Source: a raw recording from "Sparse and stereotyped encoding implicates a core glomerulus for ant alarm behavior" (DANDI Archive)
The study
The authors image odour-evoked calcium signals in the antennal lobe, the brain's first smell centre, of living clonal raider ants (Ooceraea biroi). They ask how alarm pheromones are represented across glomeruli, and how alike this is between individuals.

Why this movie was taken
It is one of many recordings in which an ant receives an alarm pheromone, a general odorant or a control. Here it is the negative control, paraffin oil alone, given from 2.3 to 7.3 s. The ant is a worker, 91-98 days into adulthood, from the unilateral alarm pheromone series. Olfactory sensory neurons express GCaMP6s, which brightens as calcium rises. Right antennal lobe; up is lateral, right is anterior, though the picture may be rotated or mirrored. Left panel: two-photon fluorescence, with dim planes brightened. Right panel: rise over the first two volumes, black (0% or less) to white (+150%); falls are not shown, and movement or depth drift can cause speckle, patches or bright edges. Each frame is a maximum projection of 8 of 33 planes, 15 µm apart, at 35-140 µm depth, so depth is lost. Sideways shifts were cancelled; bleaching was not corrected. 40 frames, about 1.2 s apart, 0 to 47.18 s; 0.385 µm per pixel. Nobody chose it for its content; it may be uneventful.

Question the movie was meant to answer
What, if anything, changes in antennal lobe fluorescence during and after paraffin oil alone?

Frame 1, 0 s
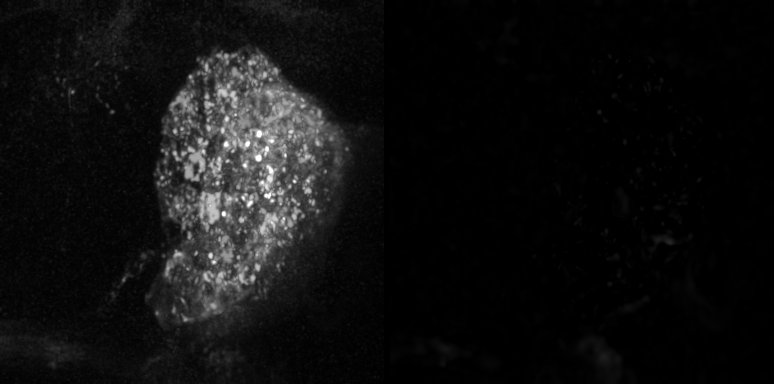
The antennal lobe is at rest, before any stimulus, and its sensory axons supply all the signal we will read. Olfactory sensory neurons in the antenna send axons here, where those sharing a receptor typically converge on one glomerulus and synapse onto projection neurons and local interneurons. Ants have an unusually large set, roughly 500 glomeruli in this species (PMC11265976). When an odorant opens the receptor channels, spikes reach the axon terminals and calcium enters, so GCaMP6s should brighten particular glomeruli. Such signals linger: in an alarm-pheromone trial of this same ant, the strongest glomerulus took more than ten seconds to fall to half its peak. Paraffin oil tests what the solvent and its delivery do without added odorant.

The axon terminals already outline the whole lobe through resting GCaMP6s fluorescence. Its many bright grains are probably varicosities or reporter-rich deposits rather than active glomeruli, and the overlapped planes hide most glomerular borders. A faint beaded strand beyond the posterior-medial edge may be sensory axons passing outside the lobe. Almost no rise appears, only weak specks and a small curved streak. This volume is part of its own baseline, so the darkness cannot prove the neurons silent; they may be firing spontaneously at a steady rate.

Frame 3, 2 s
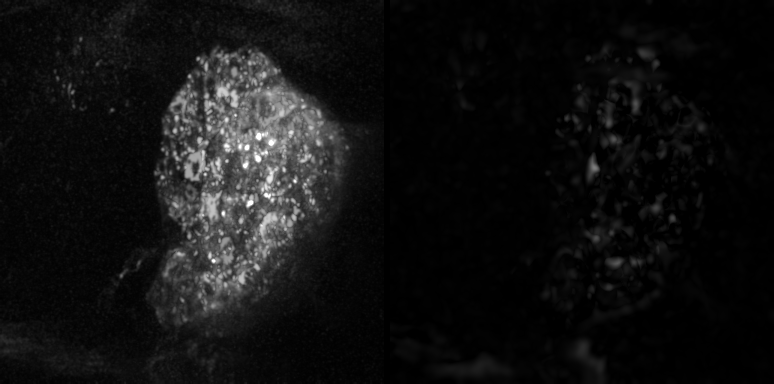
The brain has probably shifted slightly in depth at the nominal start of paraffin oil delivery, rather than its sensory axons having responded. Weak rises now pepper the whole lobe, but as small fragments and slivers beside patches that show no rise. Meanwhile, the resting pattern is rearranged: some grains fade, others appear, and a rounded, possibly glomerular outline comes into view on the anterior-medial side. Axons sharing a receptor would be expected to brighten a compact glomerulus with its grains in place.

Tissue outside the lobe changes too. A streak medial to it already brightened and faded about a second earlier, before delivery, so some movement preceded the stimulus. Muscle contraction or haemolymph pulsation could move the brain this fast; a nudge from the valve or airflow is possible too. This is also the first volume outside the baseline, so mismatch becomes easier to see. Vapour has probably not reached the antenna yet: in an alarm-pheromone trial of this ant with the same nominal start, glomeruli first brightened clearly at 6-7 s, and a closely related protocol reports a 3 s delay in redirecting the air (PMC11265976). A solvent response is therefore unlikely this early.

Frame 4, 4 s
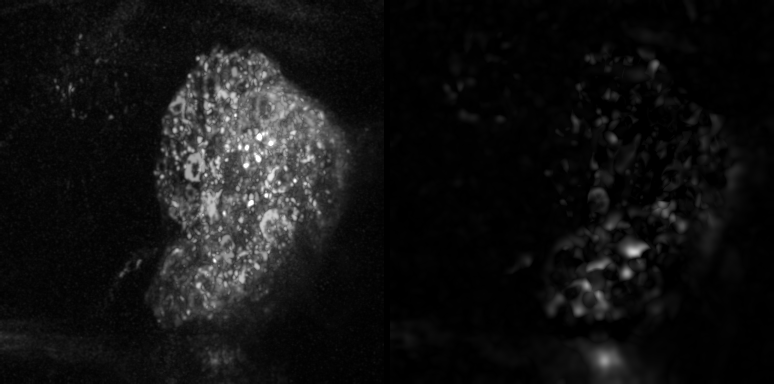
The brain has probably moved further in depth, most strongly on its medial side, just over a second after the nominal start of paraffin oil delivery. Rises have grown in the medial third of the lobe, while the lateral two-thirds keeps only faint specks. Many are crescents and slivers around patches that do not rise, as if glomerular edges were sliding into new planes. The rounded, probably glomerular outline on the anterior-medial side sharpens into a brighter crescent, and tissue beyond the lobe's medial border brightens too. Sensory axon terminals answering an odour would not readily explain that outside patch, whereas a tilt or local squeeze of the brain would.

A few medial patches are compact, one of them the strongest rise so far. Their onset fits the nominal start, but it precedes by two to three seconds the first clear glomerular responses in this ant's alarm-pheromone trial, so solvent vapour has probably not reached the antenna. A nudge, or spontaneous calcium entry, remains possible. A smooth fade in place lasting many seconds would favour calcium; an abrupt loss, or a later return without a stimulus, would favour displacement.

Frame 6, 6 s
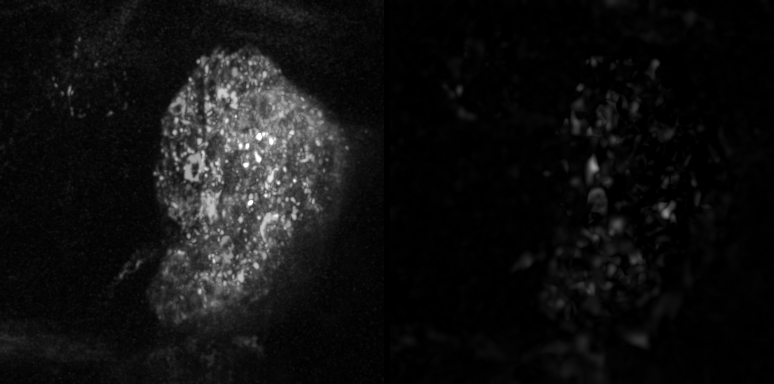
The brain has probably shifted to another depth, taking most of the apparent medial response with it just when paraffin oil vapour should be reaching the antenna. The medial rises hold nearly steady for about a second, then fall by half within a single volume, and the patch beyond the medial border collapses with them. That is the opposite of what sensory axons should do: in this ant's alarm-pheromone trial, glomeruli begin to brighten at about this time and fade only over many seconds. Receptor adaptation could not readily explain so abrupt a loss shared with tissue outside the lobe. The resting pattern changes at the same step.

The brain has not simply returned to its starting position, since scattered weak rises persist and new ones appear laterally. One compact wedge in the posterior mid-lobe, already present at 2 s, dims at 4 s and then strengthens over three successive volumes. Its growth now overlaps the time a real response would start, but its early appearance does not, and it lies against a bright ring-shaped structure, so a sliding edge is likelier than calcium entry. So far, no glomerulus shows a convincing solvent response.

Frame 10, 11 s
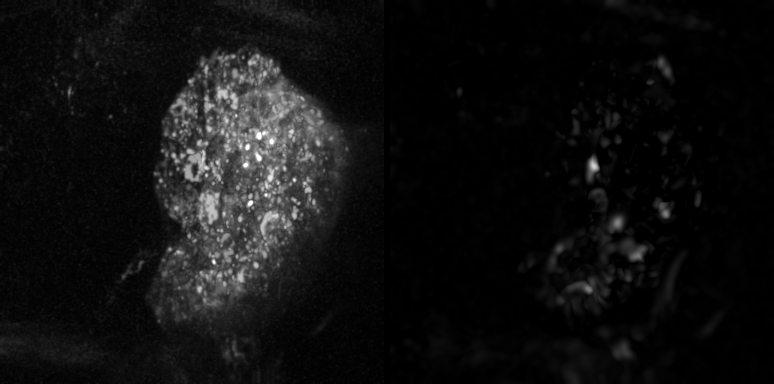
The brain probably keeps rocking in depth through the period when a solvent response should appear, rather than its sensory axons giving one. Allowing for a 3 s delivery delay, as in a closely related protocol (PMC11265976), vapour should bathe the antenna from about 5 to 10 s. Medial rises reappear abruptly at 7 s, weaken over the next two volumes, then return at 11 s. The same medial crescent and compact patches come back in nearly the same places, as if the tissue were revisiting one depth. In this ant's alarm-pheromone trial, glomeruli instead climbed over two or three volumes and faded smoothly. Tissue outside joins in: by 11 s, curved streaks have appeared along and beyond the lobe's anterior-medial edge. Haemolymph pulsation or muscle contraction could drive this, but sampling every 1.2 s may disguise a faster rhythm.

The posterior mid-lobe wedge peaks at 7 s and stays strong at 11 s. Its timing and persistence would both fit a sensory response, but it jumps to half its brightness and back between volumes, and it was visible at 2 s, so a sliding edge remains likelier. The anterior-lateral region corresponding roughly to this ant's main pheromone-responsive glomerulus stays dark.

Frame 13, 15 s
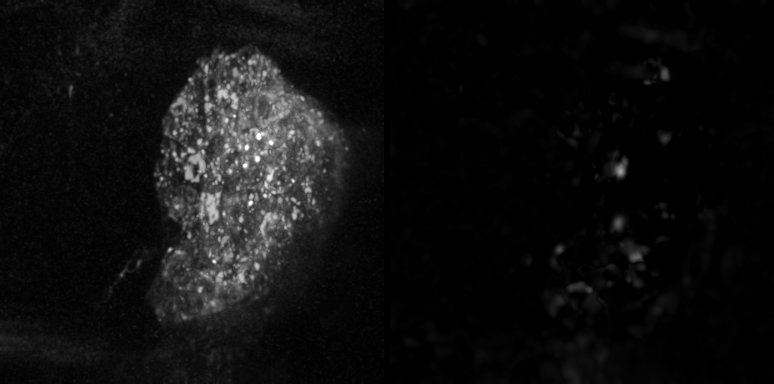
The brain has probably moved back closer to its baseline depth, about seven seconds after nominal paraffin oil delivery stopped, clearing most of the apparent response at once. Medial rises first spread into a broken ring of rounded outlines at 12-13 s, then largely vanish by 15 s, as the resting pattern comes to match the baseline better. The posterior mid-lobe wedge, strong until 12 s and about a third weaker at 13 s, disappears completely in the same step. Glomeruli in this ant's alarm-pheromone trial faded over more than ten seconds, so this sudden loss strengthens the view that the wedge was a sliding edge. The streak along the anterior-medial edge had already gone by 12 s, so different tissues do not move strictly together.

One compact patch behaves differently. Just anterior to the wedge, it appears within one volume at 12 s and is strongest at 15 s, while its neighbours fade. Spontaneous firing in the axons of one glomerulus could do this, but so could a bright structure entering the sampled planes. It starts about five seconds later than clear glomerular responses to alarm pheromone did, which argues against a direct solvent response without excluding a slow one. A few weaker medial patches also survive, so the match to baseline is incomplete.

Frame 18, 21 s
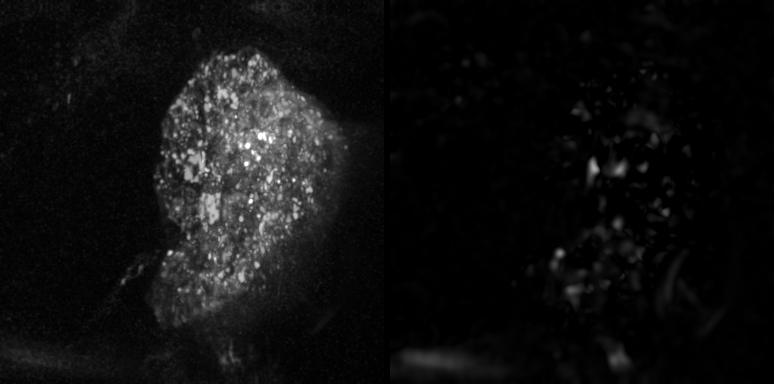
The brain is probably still rocking in depth, some 9 to 13 seconds after nominal paraffin oil delivery ended, and at 17 s it replays the pattern seen during delivery. The compact anterior-medial patch, the medial sliver and the small dot that rose at 4-5 s return at 17 s in the same places, together with the bright tissue beyond the medial border. They vanish again at 18 s, when the resting pattern briefly comes closer to baseline, and strong crescents follow at 19 s and weaker ones at 21 s. Sensory axons are unlikely to repeat a response so exactly without a stimulus, and their calcium should decay smoothly, so the 4-5 s rises probably were displacement as well. A fibrous tuft medial to the lobe, visible at 19-21 s, fits this too.

Curved streaks beyond the anterior-medial edge persist from 17 s, so a slower displacement probably underlies the fast rocking.

The posterior mid-lobe wedge returns at 16 s, weakens at 17 s and is strong again by 19 s. The compact patch beside it barely changes while everything around it flickers; sustained firing remains possible, but a lasting depth mismatch explains it equally well.

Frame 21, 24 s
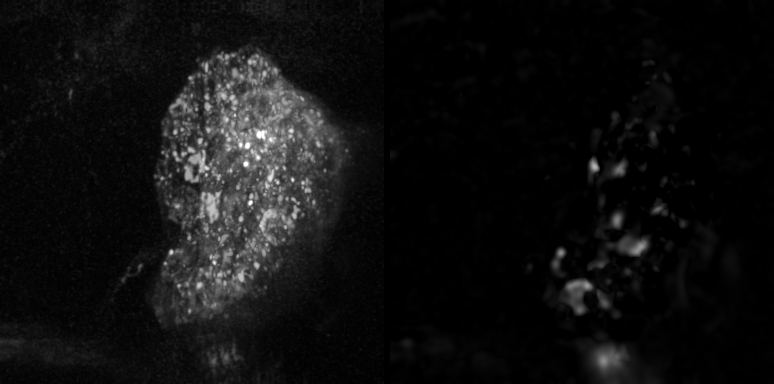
The medial brain has probably swung back to the depth it held at 19 s and stayed there for at least two volumes, some 16 seconds after nominal paraffin oil delivery ended. Slivers cross the anterior-medial lobe at 22 s, then mostly give way at 23 s to a broad medial crescent and a compact patch, both almost unchanged at 24 s. The same crescent and patch stood in the same places at 19 s, and the bright tissue beyond the medial border repeats its appearance at 4-5 s. A rounded, possibly glomerular outline also becomes clearer in the resting signal on the anterior-medial side.

As tissue beyond the medial border brightens, a band posterior to it and the anterior-medial streaks fade. Such opposite changes, recurring without a stimulus, fit a tilt or local squeeze better than sensory firing or a solvent response. Spontaneous calcium entry in a few glomeruli could also give compact, sustained rises and cannot be excluded.

The posterior mid-lobe wedge and its neighbour stay fairly steady throughout, so they probably reflect a slower, local displacement, although tonic firing remains possible.

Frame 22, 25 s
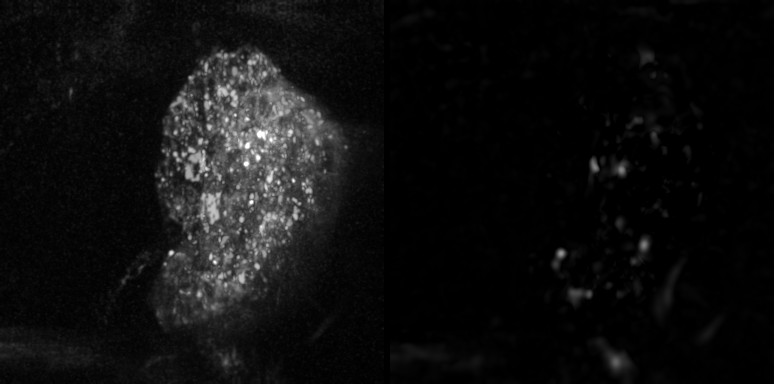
The medial brain has probably left the depth it held at 23-24 s, about 18 seconds after nominal paraffin oil delivery ended, and now lies closer to its baseline position than at any time since 18 s. Within one volume the broad medial crescent shrinks to a small remnant, and the large anterior-medial patch to a compact spot near its former anterior end. The curved streaks beyond the anterior-medial edge strengthen again, while the patch beyond the medial border shrinks back to the fibrous tuft seen at 21 s. GCaMP6s decay would not dim a glomerulus this fast, judging by this ant's alarm-pheromone trial, and would not bring up tissue outside the lobe. The resting signal agrees: the rounded anterior-medial outline breaks up. The outer tissue thus repeats its 21 s state, while the lobe itself takes up a somewhat different arrangement, so the two probably do not move as one rigid block.

The posterior mid-lobe wedge, its neighbour and a pair of posterior-medial spots largely persist, so posterior tissue probably moves less. Their steadiness still cannot separate tonic sensory firing from lasting displacement.

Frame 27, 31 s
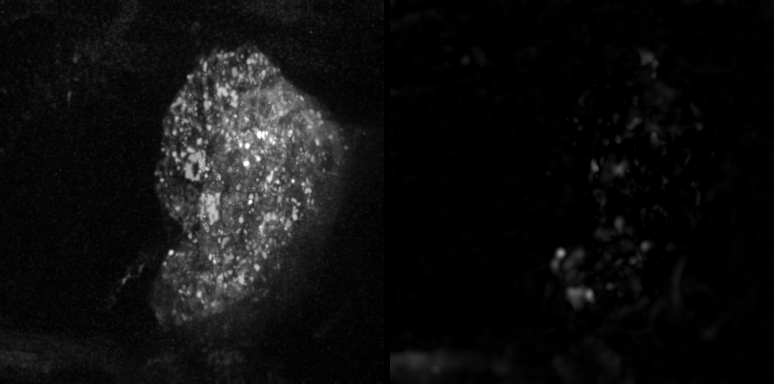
The brain is probably still rocking in depth, now about 20 to 24 seconds after nominal paraffin oil delivery ended, but over a smaller range, since the lobe's resting pattern at 31 s nearly matches that at 25 s. A posterior-medial crescent flares at 27 s and gives way within one volume, while the streaks beyond the anterior-medial edge do the opposite: they fade at 27 s, return at 28 s, fade at 29-30 s and partly return at 31 s. This exchange with tissue outside the lobe fits alternating depths. Weak, diffuse anterior-lateral rises spread at 29-30 s and shrink by 31 s, but rises remain about twice as strong medially.

Beneath the rocking, slower changes continue. The compact anterior-medial spot weakens over several volumes, while a band beside the posterior-medial pair appears at 27 s and persists, making a partial ring. The mid-lobe wedge and its neighbour hold their places but are weaker by 31 s. Gradual displacement, with some bleaching, could explain this; spontaneous calcium changes in a few glomeruli cannot be excluded.

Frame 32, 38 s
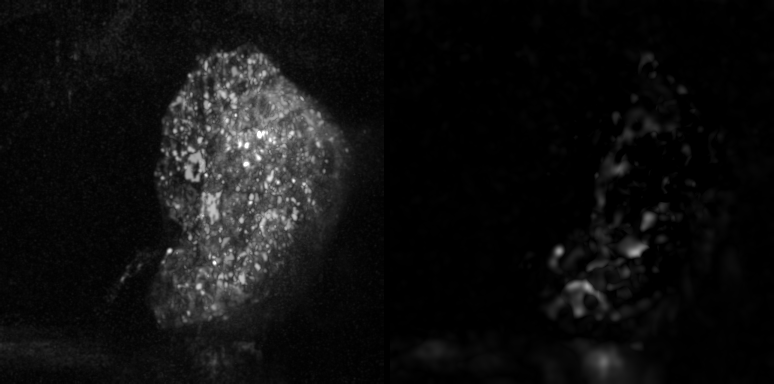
The medial brain has probably swung partly back to the depth it held at 23-24 s, now about 30 seconds after nominal paraffin oil delivery ended. By 38 s the small medial remnant has opened into a broad arch and two compact anterior-medial patches flare, while tissue beyond the medial border brightens and the anterior-medial streaks vanish. That combination marked the earlier jump, and the outer tissue repeats its 4-5 s appearance just as closely. The lobe's resting grains, however, match 27 s better than 23-24 s, so the lobe is not exactly where it was. Recurrence without a stimulus is better explained by reversible movement than by sensory axons firing, although calcium entry in those two patches cannot be excluded.

The route there also alternated: at 33 s the streaks faded while a curved band appeared from mid-lobe to the posterior-medial pair; it thinned as the streaks returned at 34 s, and the medial pattern at 36 s again resembled 31 s.

The mid-lobe wedge fades out by about 35 s, while its neighbour persists with a posterior extension. They can therefore change separately, through local displacement or the end of tonic firing in one glomerulus.

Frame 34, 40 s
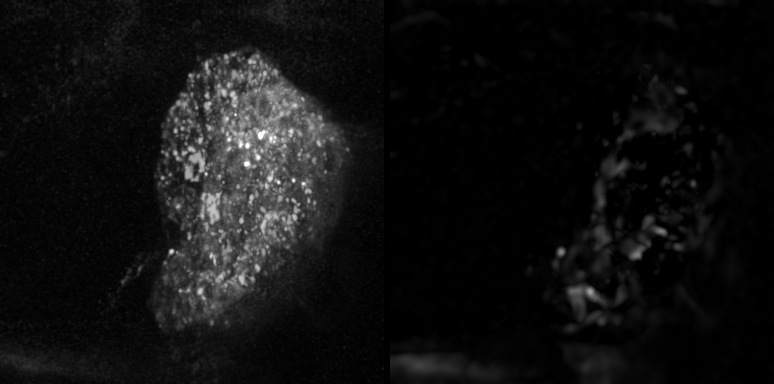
The medial brain probably holds its depth for at least two volumes, then slips away from it by 40 s, almost 33 seconds after paraffin oil ended. At 39 s the broad medial arch, both compact anterior-medial patches and the bright tissue beyond the medial border are nearly unchanged. One volume later the arch breaks into angular slivers, and the more lateral patch weakens beside a new sliver while its partner shrinks.

Outside the lobe, the patch beyond the medial border fades in the resting signal too, while the band posterior to it brightens and a weak anterior-medial streak reappears. This roughly reverses the jump at 23 s, so tilt or local squeezing again fits better than sensory axons firing. Slivers replacing patches also look more like sliding edges than GCaMP6s decay, although falling calcium could contribute.

One posterior-medial spot and the mid-lobe patch that outlasted the wedge stay in place, which still fits either less movement there or tonic firing.

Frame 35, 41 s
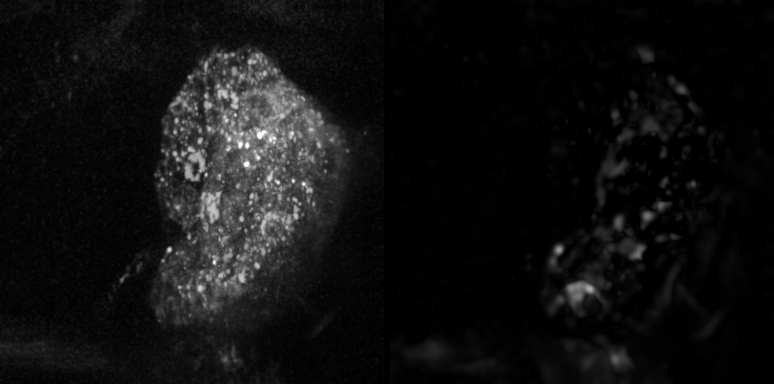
The medial brain has probably moved again within one volume, nearly 34 seconds after nominal paraffin oil delivery ended, with tissue outside the lobe returning to a state it has held several times. The fibrous tuft medial to the lobe reappears and streaks beyond the anterior-medial edge strengthen, both also visible in the resting signal, while the band posterior to the tuft weakens. That tuft and those streaks were present together at 21-22 s, 25 s and 33-36 s, usually with only weak medial crescents. This time the angular slivers inside the lobe give way to a broad, strong crescent around a rounded patch that does not rise, as if a glomerular edge were sliding past its baseline position. The lobe and its surroundings therefore probably do not move as one rigid block. Sensory-axon calcium would more readily fill a glomerulus, and would not explain the tuft.

The lateral lobe also changes, its diffuse anterior-lateral rise breaking into specks. The posterior-medial spot and one compact mid-lobe patch hold their places through this swing, so tonic firing in their axons remains possible, though a lasting local displacement explains them equally well.

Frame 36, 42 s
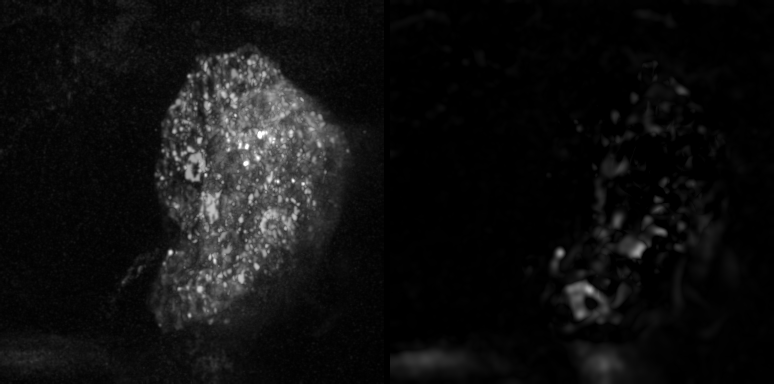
The medial brain has probably rocked again within one volume, nearly 35 seconds after paraffin oil ended, so this is unlikely to be a solvent response. The broad medial crescent closes into an angular ring around a smaller core that still does not rise. Sensory axons filling a glomerulus with calcium could shrink that core, but tissue outside the lobe changes too: the fibrous tuft blurs, the band posterior to it strengthens, and the anterior-medial streaks weaken and shift.

The rounded anterior-medial outline sharpens in the resting signal, as at 23-24 s, yet the posterior band now brightens instead of fading. My picture of the brain revisiting a few fixed depths was therefore too simple; it probably tilts or deforms differently each time.

Anterior-lateral rises shrink further. The posterior-medial spot holds, and the compact mid-lobe patch brightens slightly, which leaves tonic firing or slower local displacement possible there.

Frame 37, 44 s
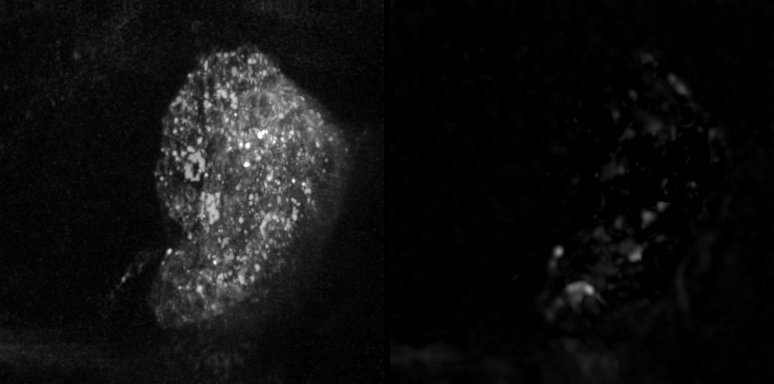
The medial brain has probably rocked again within one volume, about 36 seconds after paraffin oil ended, so a direct solvent response remains unlikely. The angular medial ring loses its medial side but keeps its lateral arc, returning to an open crescent. Falling calcium in sensory axons could dim part of a glomerulus, yet the fibrous tuft and the band posterior to it, both outside the lobe, fade at the same step. The resting signal changes too: the rounded anterior-medial outline breaks open, and the strand beyond the posterior-medial edge shows a longer stretch.

Not everything falls together. The compact anterior-medial patch shrinks as two small patches lateral to it strengthen and change shape, an exchange that fits uneven tilt or squeezing.

The posterior-medial spot holds again, but the compact mid-lobe patch weakens, so its slight brightening at 42 s was probably just flicker. That spot may still reflect tonic firing or lasting displacement.

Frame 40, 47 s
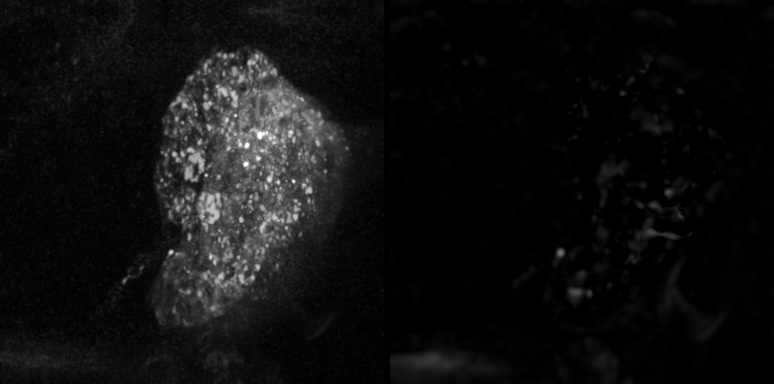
The medial brain is probably still shifting in depth as the recording ends, about 40 seconds after nominal paraffin oil delivery stopped. The medial crescent shrinks over successive volumes to a compact patch with a small bead beside it, then both dim. Such a gradual loss could include GCaMP6s decay in sensory axons, but thin branching slivers replace the compact anterior-medial patch at 47 s, when streaks beyond the anterior-medial edge strengthen into a fork, so tissue outside the lobe is being displaced too.

The mid-lobe patch lengthens medially at 45 s, then shortens again; it has faded slowly since 15 s, a course that either waning activity or slow displacement could give. The posterior-medial spot stays put, still compatible with tonic firing or lasting displacement.

Overall, no glomerulus shows a convincing response to paraffin oil during or after delivery. No rise has the course of this ant's alarm-pheromone responses, which began clearly at 6-7 s, peaked at about 10 s and faded smoothly over more than ten seconds. The recurring, unprompted changes mainly suggest brain movement, which could still hide a weak solvent or airflow response, or spontaneous activity.

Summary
Olfactory sensory neurons carry odour information from the antenna into the antennal lobe, where axons sharing a receptor typically converge on one glomerulus. Their firing admits calcium, so GCaMP6s should brighten whole glomeruli. At 0 s these axons already outline the lobe through resting fluorescence. Small fragmented rises appear at 2 s, grow medially at 4-5 s and fall by half at 6 s. In this ant's alarm-pheromone trial, glomeruli first brightened clearly only at 6-7 s, so the early rises probably precede the vapour. Medial rises recur at 7, 11-12, 19, 23-24 and 38-42 s, and the 4-5 s pattern itself returns at 17 s without a stimulus. They mostly form crescents, slivers and rings, and tissue outside the lobe changes with them. The brain was therefore probably rocking and deforming in depth, medially most of all, over a slower positional drift. The posterior mid-lobe wedge peaked at 7 s, vanished at 15 s, returned at 16 s and faded by 35 s. A patch beside it appeared at 12 s and faded slowly, and a posterior-medial spot persisted to the end. Resting brightness fell by about a tenth over the first 17 s, then changed little. By 47 s most rises are weak, though the tissue is still shifting.

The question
The movie answers this partly. Fluorescence changes during and after paraffin oil, but no glomerulus shows a convincing response. The 4-5 s rises come too early and collapse together with a patch outside the lobe; their return at 17 s favours movement. From 6 to 13 s, when a response is expected, medial rises flicker from volume to volume, whereas this ant's pheromone response rose over a few volumes and halved only after more than ten seconds. The region roughly matching its main pheromone-responsive glomerulus stays dark. Another ant's paraffin oil trial also flickers at 2-5 s and goes quiet by 7 s, so a nudge at delivery onset is possible. A weak response to solvent vapour or airflow could still be hidden: movement is large, the baseline has only two volumes, falls are not displayed, and this is one trial in one ant. Honey bee antennal lobes do respond to clean air (PMC8691435).

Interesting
1. The patch beside the wedge is the most calcium-like change here. It appears within one volume at 12 s, peaks at 15 s and takes roughly 15-20 s to halve, while the medial tissue rocks. Spontaneous or delayed firing in one glomerulus would fit; a displaced boundary would too. Confidence is low; repeated controls and a calcium-insensitive marker in the same axons would test it.

2. The posterior-medial spot holds steady from about 19 s while its neighbours change. It matches a single bright grain in the resting signal that flickers in and out before then, so a varicosity or reporter deposit moved into view seems likelier than a whole active glomerulus. Confidence is moderate; silencing the antenna would test it.

3. The medial brain seems to deform more than the lateral lobe, recurrently but irregularly. Muscle contraction, gut movement or haemolymph pumping could drive this. I am fairly confident of the movement, but its source is a guess. Faster imaging alongside recordings of heartbeat and head muscles could identify it.

4. A beaded, looped strand beyond the posterior-medial edge is visible throughout. It may be sensory axons bypassing the lobe toward another target. Confidence is low; antennal dye fills and high-resolution anatomy of fixed brains could trace it.

